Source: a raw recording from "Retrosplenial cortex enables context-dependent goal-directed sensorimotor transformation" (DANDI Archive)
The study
Thirsty head-fixed mice learn to lick for water after a brief whisker deflection, but only while one of two background noises plays; licking after a tone is always rewarded. The authors image the dorsal cortex and, in some sessions, aim a blue laser at one cortical site per trial, to ask how context changes the flow of activity from sensation to movement.

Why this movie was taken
It is one of many sessions, a control with a calcium-insensitive protein. Awake mouse PB197 probably carries tdTomato (line inferred) and probably no ChR2, so brightness changes reflect blood, movement or stray light, not calcium. Widefield view of the left dorsal cortex through the skull, as dF/F from -2.9% (black) to +3.1% (white); single cells are not resolved. Anterior right, lateral up, midline along the bottom; top right corner is outside the brain. Pixels 27.8 µm, enlarged 2x. Frames are 0.1 s apart (5 averaged). Four 5 s trials are joined, so the picture jumps at 5, 10 and 15 s. Pink noise (whisker rewarded). Tone at 1 s, first lick about 2.1 s, water, laser 1-2 s at x 72%, y 60%. No stimulus at 6 s, whisker deflection at 11 s, no stimulus at 16 s: no lick response, each with 1 s of laser just off the left edge. Other movements are not listed. No haemodynamic, motion or bleaching correction.

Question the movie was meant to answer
Without a calcium sensor, does the signal change with the stimuli, laser or licking, and if so where and when?

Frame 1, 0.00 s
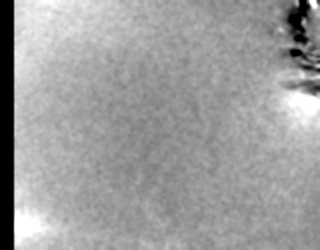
The left dorsal cortex of an awake, thirsty mouse is being viewed through the skull, from visual and retrosplenial areas posteriorly, through whisker and other somatosensory cortex, to the motor areas anteriorly. In this task, whisker input normally excites barrel cortex and then motor areas, while context determines whether licking follows. This mouse probably carries tdTomato, whose fluorescence does not report calcium, so spiking should not brighten it directly. Activity can still act through blood: active neurons make arterioles dilate, and over about a second the extra haemoglobin absorbs more excitation and emitted light. Licking can also shift the brain, and laser light can leak into the camera. The trials will test how much of these effects appears around tone, laser, licking and whisker deflection.

Now, a second before the tone, the cortex shows no area-specific pattern. Most of it sits slightly above its reference level, as expected when the reference is each point's own low level, and no barrel or motor field is outlined. Stronger positive patches, above 2%, lie at the posterolateral corner, the posteromedial corner and the anterior edge beside non-brain tissue. With no scheduled stimulus yet, they probably reflect edge movement, large vessels or stray light; one frame cannot separate these.

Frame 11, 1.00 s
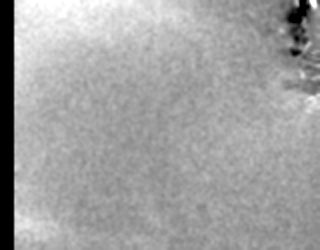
The cortex changes before any stimulus can have acted through its blood: the posterolateral margin brightens gradually over the second and is strongest at tone onset. Because this climb begins earlier, it is not a tone response. Falling local blood volume, and so less haemoglobin absorption, could cause it, but so could slow movement or uneven light.

The posteromedial patch fades, returns and fades again within the second, and a thin curved line near the midline, probably a surface vessel, comes and goes. Changes this fast and reversible suggest breathing, pulse or small body movements rather than slow arteriole dilation, supporting the earlier edge-movement reading.

The anterior edge patch collapses between 0.8 and 1.0 s, while the adjacent non-brain tissue becomes less dark. Opposite changes across this edge suggest a shift at the edge, perhaps a movement near the tone, although stray light could contribute. No bright spot marks the laser site in anterior cortex yet.

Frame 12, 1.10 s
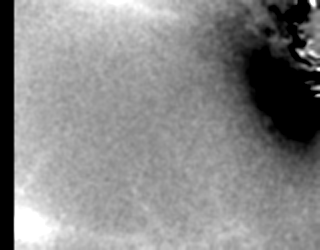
The anterolateral edge of the cortex loses signal abruptly within 0.1 s of tone and laser onset: a broad patch beside the non-brain tissue falls below the -2.9% floor, with a graded rim spreading into frontal cortex. Arterioles dilate too slowly to produce so large a drop this early, and without a calcium sensor it cannot be read directly as neuronal silencing. The non-brain tissue changes texture in the same frame, so the mouse probably moved with the tone, perhaps in a startle, shading or displacing this edge. First lick is still a second away.

The laser target lies posteromedial to the patch and shows no focal change. Leaked laser light should add signal, so simple leakage does not explain the loss, but another light-related effect coinciding with laser onset remains possible.

The posteromedial corner brightens strongly at the same time, consistent with whole-brain movement, though it has fluctuated before. Barrel cortex stays nearly flat.

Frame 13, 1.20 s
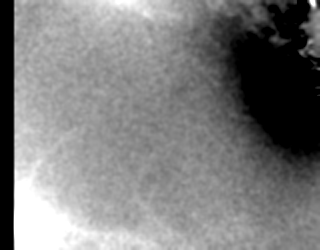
The two opposite ends of the dorsal cortex keep diverging, which fits the brain or head still being displaced after the tone better than any cortical response. The signal loss spreads another few hundred micrometres posterolaterally and medially from the anterolateral edge. Meanwhile the posteromedial gain, over retrosplenial cortex, grows severalfold in area within 0.1 s and extends along the midline.

Barrel and other central cortex between them stays almost level. A tilt or shift against uneven illumination could produce this pattern, strongest at the borders. Emptying of a large midline vein might add to the posterior gain by removing haemoglobin, but this is a guess, and arteriole dilation remains too slow. Non-brain tissue changes again too, so the mouse probably is still moving, perhaps preparing to lick, with the first lick 0.9 s away.

The laser target, now near the advancing dim rim, shows no focal spot. Because laser and tone began together, this trial cannot fully separate them.

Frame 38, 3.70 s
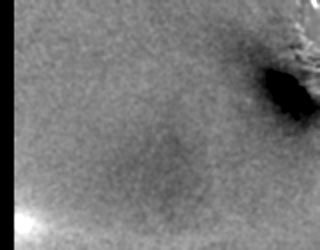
The cortex goes through a large, reversible disturbance that outlasts both tone onset and laser, which fits sustained movement through reward better than a light effect. By 1.4 s, well before the first lick, the loss reaches the posterolateral margin, reversing its earlier gain. By 2.0 s it spans the whole lateral border, and it is widest around 2.5-2.9 s, well after the laser ends, when central cortex also falls to about -1%. Most of it recovers within half a second, too fast for arterioles, leaving a small anterolateral remnant as the posteromedial gain also shrinks. Thin bright lines near the midline and in frontal cortex, strongest around 2.0-2.4 s, look like vessels displaced or defocused against the reference image.

Medial central cortex behaves differently: relative to barrel cortex it darkens steadily, from about 0.4% above at 2.4 s to 0.7% below by 3.7 s, while the edges and surrounding cortex recover. Shared shifts largely cancel in this comparison, so its gradual onset, interior position and persistence suggest extra blood absorbing light, perhaps after activity linked to licking or body movement, though residual displacement could contribute. It lies posterior to the laser target, which still shows no focal change.

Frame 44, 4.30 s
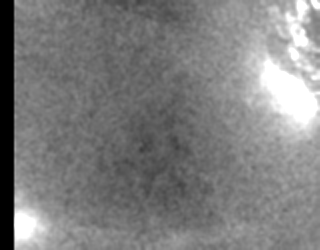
The cortex now shows two processes running at different speeds. The medial central patch deepens to about -0.9% by 4.0 s and then levels off, while the dimming spreads laterally and posteriorly, so that by 4.3 s most of the surrounding cortex is slightly darker too and the patch stands out less. This build-up, about two seconds after the first lick, strengthens the reading of rising blood volume: arterioles probably dilate after movement- or lick-related activity, or with arousal, and the added haemoglobin absorbs light. The medial position would suit limb or trunk cortex, and in other mice limb cortex fills strongly with blood during body movement (PMC8802326), but no map confirms this here, and a slow shift in position remains possible.

The anterolateral edge instead loses its dark remnant within 0.1 s, flickers near baseline, then swings above the +3.1% ceiling between 4.2 and 4.3 s, together with adjacent non-brain tissue. Blood cannot reverse that fast, and the laser has been off for over two seconds, so renewed movement or movement-related stray light is likelier. The lateral margin also dims from about 4.0 s, whereas the posteromedial gain persists, so the edges have not settled.

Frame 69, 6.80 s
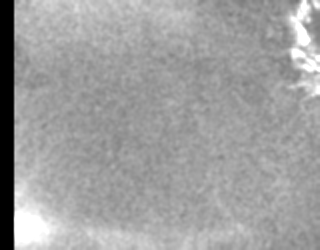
The first trial ends with the central dimming lifting. It stays broad until 4.6 s, then central cortex brightens by about 0.2-0.3% in a single 0.1 s step and is close to its reference by 4.9 s. That step is too fast for arterioles to constrict, and fine vessel outlines appear within the area, so displacement contributes to the recovery; falling blood volume may account for the rest. The level cortex at 5.1 s belongs to another trial.

In this second trial the cortex moves without any task stimulus. The anterolateral edge is bright at 5.1 s, swells by 5.6 s, shrinks, rebounds at 6.4 s and nearly vanishes by 6.8 s; the posteromedial patch also waxes and wanes. Because these swings begin before the 6 s laser, spontaneous movement probably drives most of them.

With laser but no tone or lick, the edge shows no deep loss at laser onset, where the first trial had one. The laser site differs, and one trial of each cannot show which event mattered. Central cortex stays nearly even; 0.8 s after laser onset is too early to exclude a slower blood response.

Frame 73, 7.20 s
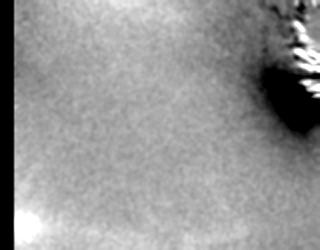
The anterolateral edge of the cortex again loses signal abruptly, now without tone or lick, so such a deep loss needs neither. A faint shadow appears at 7.0 s, and by 7.2 s a broad patch is below the floor with a graded rim into frontal cortex.

The drop is again too fast for arteriole dilation. It begins as the laser ends, whereas the first trial's began at laser onset, so a simple light effect would not explain both. Self-generated movement probably does, though a reaction to the laser ending remains possible. Texture changes at the non-brain border support displacement.

The posteromedial patch shrinks after 7.0 s rather than expanding, so the first trial's opposed change of the two ends is not present yet. Central cortex stays even and slightly brighter, with no sign of blood-related dimming 1.2 s after laser onset.

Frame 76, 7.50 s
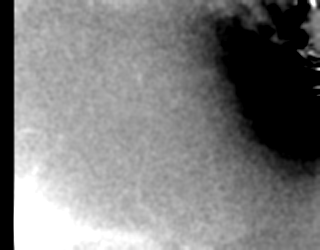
The whole dorsal cortex now appears to be displaced by a spontaneous body or head movement, since its two opposite ends change together. Between 7.2 and 7.4 s the anterolateral loss advances more than half a millimetre into frontal cortex and along the lateral border, then advances more slowly to 7.5 s. Over the same frames the posteromedial gain spreads from its corner across retrosplenial cortex and far along the midline. The first trial's opposed pattern has thus returned, without tone or lick.

The laser has been off for up to half a second while both ends keep changing, so leaked light cannot explain the gain, though a reaction to laser offset remains possible. Non-brain tissue also darkens abruptly, between 7.2 and 7.4 s, which fits movement or shading more than cortical blood flow. Central cortex stays nearly level, with no clear blood-related dimming yet.

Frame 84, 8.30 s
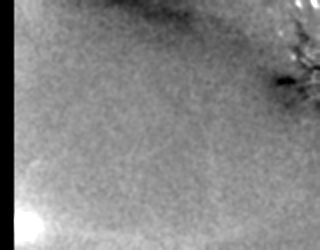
The brain or head is probably settling back after a brief spontaneous movement, since both ends of the dorsal cortex return together. The anterolateral loss peaks at about 7.6 s, then retreats toward the non-brain border, fastest between 7.6 and 7.9 s, until only a speck remains at 8.3 s. The posteromedial gain withdraws from the midline and retrosplenial cortex to its corner. Recovery within about 0.7 s is quick for dilated arterioles to constrict, and coupled recovery of opposite signs favours displacement over blood flow. The episode lasts about 1.3 s, shorter than the first trial's, which included licking and reward.

The middle of the lateral margin does not follow: it dims abruptly at 7.6 s and a dark band remains there at 8.3 s, although the posterolateral corner recovers. That could be residual displacement or slower blood filling; these frames cannot decide. Central cortex is slightly and evenly darker than at 7.5 s, without the first trial's medial patch. That patch appeared about two seconds after its movement began, so a delayed blood response could still follow here.

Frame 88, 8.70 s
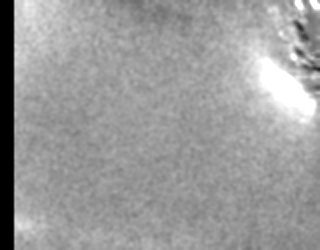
The brain or head probably returns toward the position it held before the movement, because both ends of the dorsal cortex keep changing together. The anterolateral remnant persists at 8.4 s, fades at 8.5 s and gives way to a faint gain at 8.6 s, which within 0.1 s becomes a broad patch above the +3.1% ceiling, with a halo into frontal cortex. Meanwhile the posteromedial gain shrinks steadily and is almost gone by 8.7 s, though it does not turn negative. The edge was about as bright before the 6 s laser, so this looks more like a return than a swing to the opposite side. Blood cannot empty from tissue this fast, and the laser has been off for 1.7 s, so self-generated movement is likelier, although stray light could add to the anterior gain.

The lateral dark band holds until 8.6 s, then largely fades in the same frame as the anterior jump. This shared timing favours displacement over the slow blood filling I left open. Central cortex stays even, without the first trial's medial patch, about 1.5 s after the large movement began; a later blood response remains possible.

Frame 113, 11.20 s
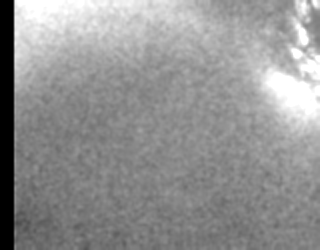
The cortex darkens broadly but briefly as the mouse keeps moving, about two seconds after the spontaneous movement began. Central cortex loses about 1% between 8.8 and 9.1 s, in steps shared with changes at the borders, and shows no medial patch like the first trial's. Thin vessel outlines turn dark as the anterior edge jumps at 9.1 s, whereas they were bright during the first trial. Displacement or a change of focus therefore explains this dimming better than slow arteriole dilation, though added haemoglobin could contribute. Meanwhile the anterior gain flickers, collapses by 9.5 s and surges again at 9.8-9.9 s, when central cortex brightens by about 0.8% in 0.2 s, again too fast for blood.

The frames from 10 s belong to a new trial. Its posterolateral margin and anterior edge are already bright before the whisker deflection at 11 s, and medial and central cortex dip abruptly at 10.9 s, so none of these starts as a whisker response. At 11.2 s barrel cortex shows no distinct focus against its surround. In other mice, a brief whisker stimulus evokes a rapid response with a calcium sensor but no clear one with tdTomato (PMC8285666). This fits an insensitive protein; a blood response would still be too early.

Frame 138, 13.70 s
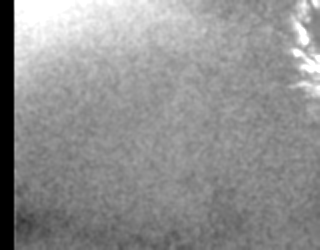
The whisker deflection brings no visible local response in barrel cortex. By 13.7 s, long enough for active tissue to start filling with blood, central cortex is still nearly even and the posterolateral margin is brighter rather than darker. A small or masked blood response remains possible, but nothing like the first trial's medial dimming appears.

The mouse probably moves again about 1.1 s after the deflection. The anterior edge gain fades by 12.0 s, drops briefly below its reference at 12.1-12.2 s, surges above the ceiling by 12.4 s, then is almost gone by 13.7 s, while the non-brain tissue changes texture and returns to its earlier pattern. Central cortex dips by about 0.7% as the edge flips, reaching its lowest at 12.3 s, and recovers over the next half second. The laser ends around 12 s, so leaked light cannot explain the surge, though a reaction to laser offset could.

The posteromedial corner, dark since before the deflection, fluctuates by 1-2% within 0.1 s at times, most clearly at 13.5-13.6 s, together with the midline and frontal cortex. Such jumps fit breathing or small movements, not slow filling of retrosplenial tissue or midline veins.

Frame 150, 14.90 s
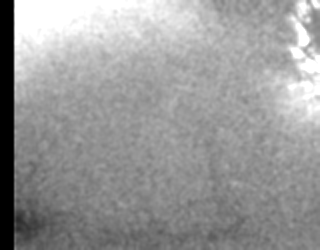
The dorsal cortex is probably shifting slowly as the mouse changes posture, because separate borders and central cortex brighten together. From 13.9 to about 14.5 s the posterolateral gain spreads forward along the lateral margin, the anterior edge patch regrows, and central cortex rises evenly by about 0.5%. Central cortex then falls back by 14.9 s, while the borders ease only slightly.

The posteromedial corner and the midline stay dark, as they have through most of this trial, with only a small extra step at 14.3 s and no smooth change that mirrors the other borders. The bright lateral and anterior edges and dark medial corner resemble the first trial's displacement pattern with its signs reversed, but this arrangement was already present before the whisker deflection, so it is a held posture as much as a new movement.

Reduced blood volume could brighten lateral and central cortex, but would not readily explain the matching gain at the anterior edge. Nearly four seconds after the whisker deflection, barrel cortex still shows no local dimming, so any blood response to this unlicked stimulus is small or masked by movement.

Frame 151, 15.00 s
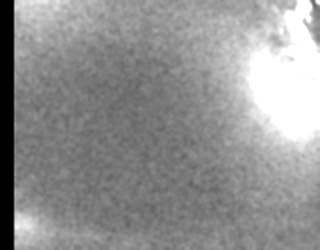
The cortex at 15.0 s belongs to the fourth trial, recorded at another time, so the sudden contrast with 14.9 s is a join, not a response in the tissue. It does show the state in which the mouse enters this trial, a second before the laser and with no stimulus scheduled.

The anterolateral edge already exceeds the +3.1% ceiling across a broad patch, with a halo into frontal cortex. Neither this trial's laser nor any task event can have caused this, so the mouse is probably already moving or holding a different posture, with stray light possibly adding to it. The posteromedial corner is also modestly brighter, so both ends are raised together, as at 0 s. A single tilt that drives them in opposite directions therefore cannot explain every edge change.

Central cortex is faintly darker than at the end of the previous trial, without an outlined area. Slightly more blood or a small displacement could do this, and one frame cannot say which.

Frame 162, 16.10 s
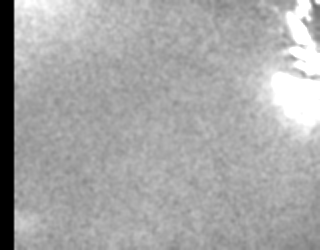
The cortex drifts up toward the level at which the other trials began, before the laser starts, possibly as blood volume falls after earlier activity or movement. Central cortex brightens evenly by about 1% from 15.0 to about 15.5 s, then nearly levels off. With no calcium sensor, less haemoglobin absorption is a reasonable cause for so diffuse a rise over half a second, though slow displacement could also produce it. The anterior edge gain shrinks gradually over the whole interval while central cortex rises, so a uniform change in light cannot explain both; the mouse is probably also settling from the posture in which it entered the trial.

The posteromedial corner instead dims at 15.3 s, brightens until 15.8 s and dims again by 15.9 s. This fits breathing or small movements better than arteriole dilation, as in the first trial.

The laser turns on near 16.0 s, just beyond the posterior edge, but no abrupt gain appears there by 16.1 s. The posterolateral brightening was already present. Leakage is therefore small or hidden, and a blood response would still be too early.

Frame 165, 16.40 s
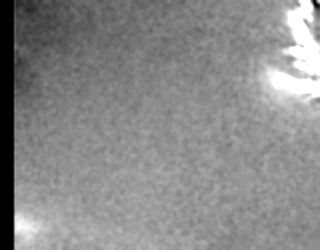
The dorsal cortex is probably displaced by another quick movement, 0.1-0.3 s after laser onset, with no tone or whisker stimulus. At 16.2 s the medial part of the anterior edge gain collapses while a strong posteromedial gain appears; by 16.3 s this gain spreads along the midline as posterolateral cortex turns from bright to dark. The two posterior corners thus move in opposite directions, as in the earlier shifts, although the anterior edge never falls below baseline.

By 16.4 s the posteromedial gain has shrunk to a small spot while the laser is still on, so steady light leakage cannot explain it. A startle-like reaction to the laser remains possible, as does spontaneous movement.

Central cortex brightens slightly, then darkens almost evenly between 16.2 and 16.4 s, too fast for arterioles to dilate. Movement or light can therefore change even central cortex, which weakens my blood-volume reading of its brightening at 15.0-15.6 s. The posterolateral darkening persists, so the brain has not simply returned to its earlier position.

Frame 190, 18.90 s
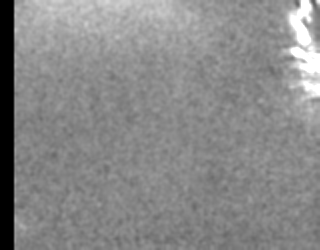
The mouse probably holds a shifted posture for about two seconds, then moves again. The posterolateral cortex stays dark through 18.1 s, clears by 18.5 s and is brighter than its reference along the lateral margin by 18.9 s. Blood filling could have added to so lasting a darkening, but its onset within 0.1 s and its reversal as the other borders change favour displacement.

The anterior edge gain swells by 16.8 s, shrinks by 18.1 s, sharpens again at 18.5 s, then largely collapses by 18.9 s. The posteromedial gain waxes and wanes repeatedly, returning strongly at 18.5 s before nearly vanishing. The laser ended near 17.0 s, so leakage cannot explain these later swings.

Central cortex is slightly brighter at 17.2 s and faintly darker by 18.1-18.5 s, about two seconds after the quick movement. That delay matches the earlier dimming and could reflect added blood, but the change is small and displacement could produce it. No local patch resembles the first trial's.

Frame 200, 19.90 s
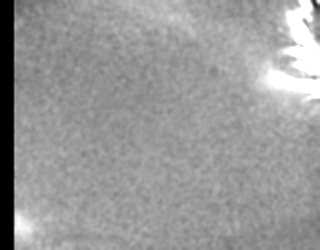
The cortex may lose a little blood before the mouse moves once more, nearly three seconds after the laser ended. Central cortex brightens faintly and evenly from about 19.2 to 19.6 s while the anterior edge barely changes. That pace suits falling haemoglobin absorption, but the posteromedial corner brightens too, unevenly, over the same interval, so slow displacement could explain both.

The movement itself is abrupt: between 19.6 and 19.7 s a broad anterior patch exceeds the ceiling, and by 19.9 s it has narrowed to a band as the adjacent non-brain pattern shifts. The posteromedial gain spreads and shrinks with it, peaking at 19.8 s. Posterolateral cortex loses its gain within 0.2 s, falling nearly to its reference, a milder version of the reversal at 16.3 s and again too fast for arterioles.

Across these four trials, without a calcium sensor, the largest signals sit at the borders and recur without tone, whisker input or licking. No focal barrel response or clear laser spot appears. The gradual medial dimming after licking in the first trial remains the best candidate for blood, though uncorrected motion leaves it unproven.

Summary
In this task, whisker or tone input normally drives sensory then motor cortex. This mouse probably carries a calcium-insensitive protein, so brightness reports blood, movement or stray light instead. The cortex was not quiet. At 1.1-1.2 s, with tone and laser onset, the anterolateral edge lost signal while the posteromedial corner gained, and the disturbance lasted through licking. Medial central cortex then darkened gradually relative to barrel cortex from about 2.7 s, stayed dim to 4.6 s, probably as arterioles dilated and haemoglobin rose, and was close to its reference by 4.9 s. Without tone or lick, the same opposed edge pattern returned at 7.0-8.3 s and was undone by 8.7 s; a brief broad dimming followed at 8.8-9.1 s, gone by 9.9 s, in fast steps that suit movement better than blood. After the whisker deflection at 11 s, barrel cortex showed no local response, while the anterior edge dipped and surged at 12.1-12.4 s and the lateral and anterior borders brightened more slowly at 13.9-14.5 s. In the last trial quick shifts came at 16.2-16.4, 18.3-18.6 and 19.6-19.9 s. Self-generated movement probably drove most edge changes.

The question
Partly answered. The signal does change without a calcium sensor, beyond ±3% at the borders and less in central cortex. The tone-laser-lick trial has the longest disturbance (1.1-4.7 s), but similar edge changes occur without tone or lick (7.0-8.7 s) or before any event (15.0 s), so they are not specific to these. In another session of this mouse, a rewarded tone without laser was followed by the same abrupt anterolateral loss before the first lick, so the laser is not needed for it. The whisker deflection gives no barrel focus at 11.2 s or local dimming by 14.9 s, in line with other tdTomato mice (PMC8285666). No laser spot appears at 1.1-2.0 s; later sites lie outside the view. The gradual dimming after licking may be blood. One trial per condition, coincident tone and laser, and uncorrected motion prevent firm attribution.

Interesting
1. Medial central cortex dims gradually about one to two seconds after licking begins, while the edges recover (2.7-4.6 s). This could be blood filling of limb or trunk cortex, which in other mice follows body movement (PMC8802326), or arousal-related dilation. Moderate confidence: a similar patch followed a rewarded tone in another control mouse, but not one without laser in another session of this mouse, and vessel outlines suggest some displacement. Test with haemoglobin-sensitive reflectance imaging, an area map and motion registration.

2. Opposite cortical borders change together with opposite signs, then return (7.2-8.7 s). The brain may shift or tilt inside the skull; in other mouse work, locomotion, chewing and licking move the brain relative to the skull (PMC12119086). Fairly confident of movement, unsure whether brain, skull or facial tissue moves. Test with body video, muscle recordings and tracking of skull and brain landmarks.

3. Edge shifts occur near laser onset (1.1, 16.2 s) or offset (7.0-7.2, 12.1-12.4 s). The mouse may see or feel the light. Low confidence, since other shifts (9.8, 18.6, 19.7 s) do not match; a similar drop at laser onset without other stimuli occurred once in another session of this mouse. Test with many trials, masking light and a blocked beam.

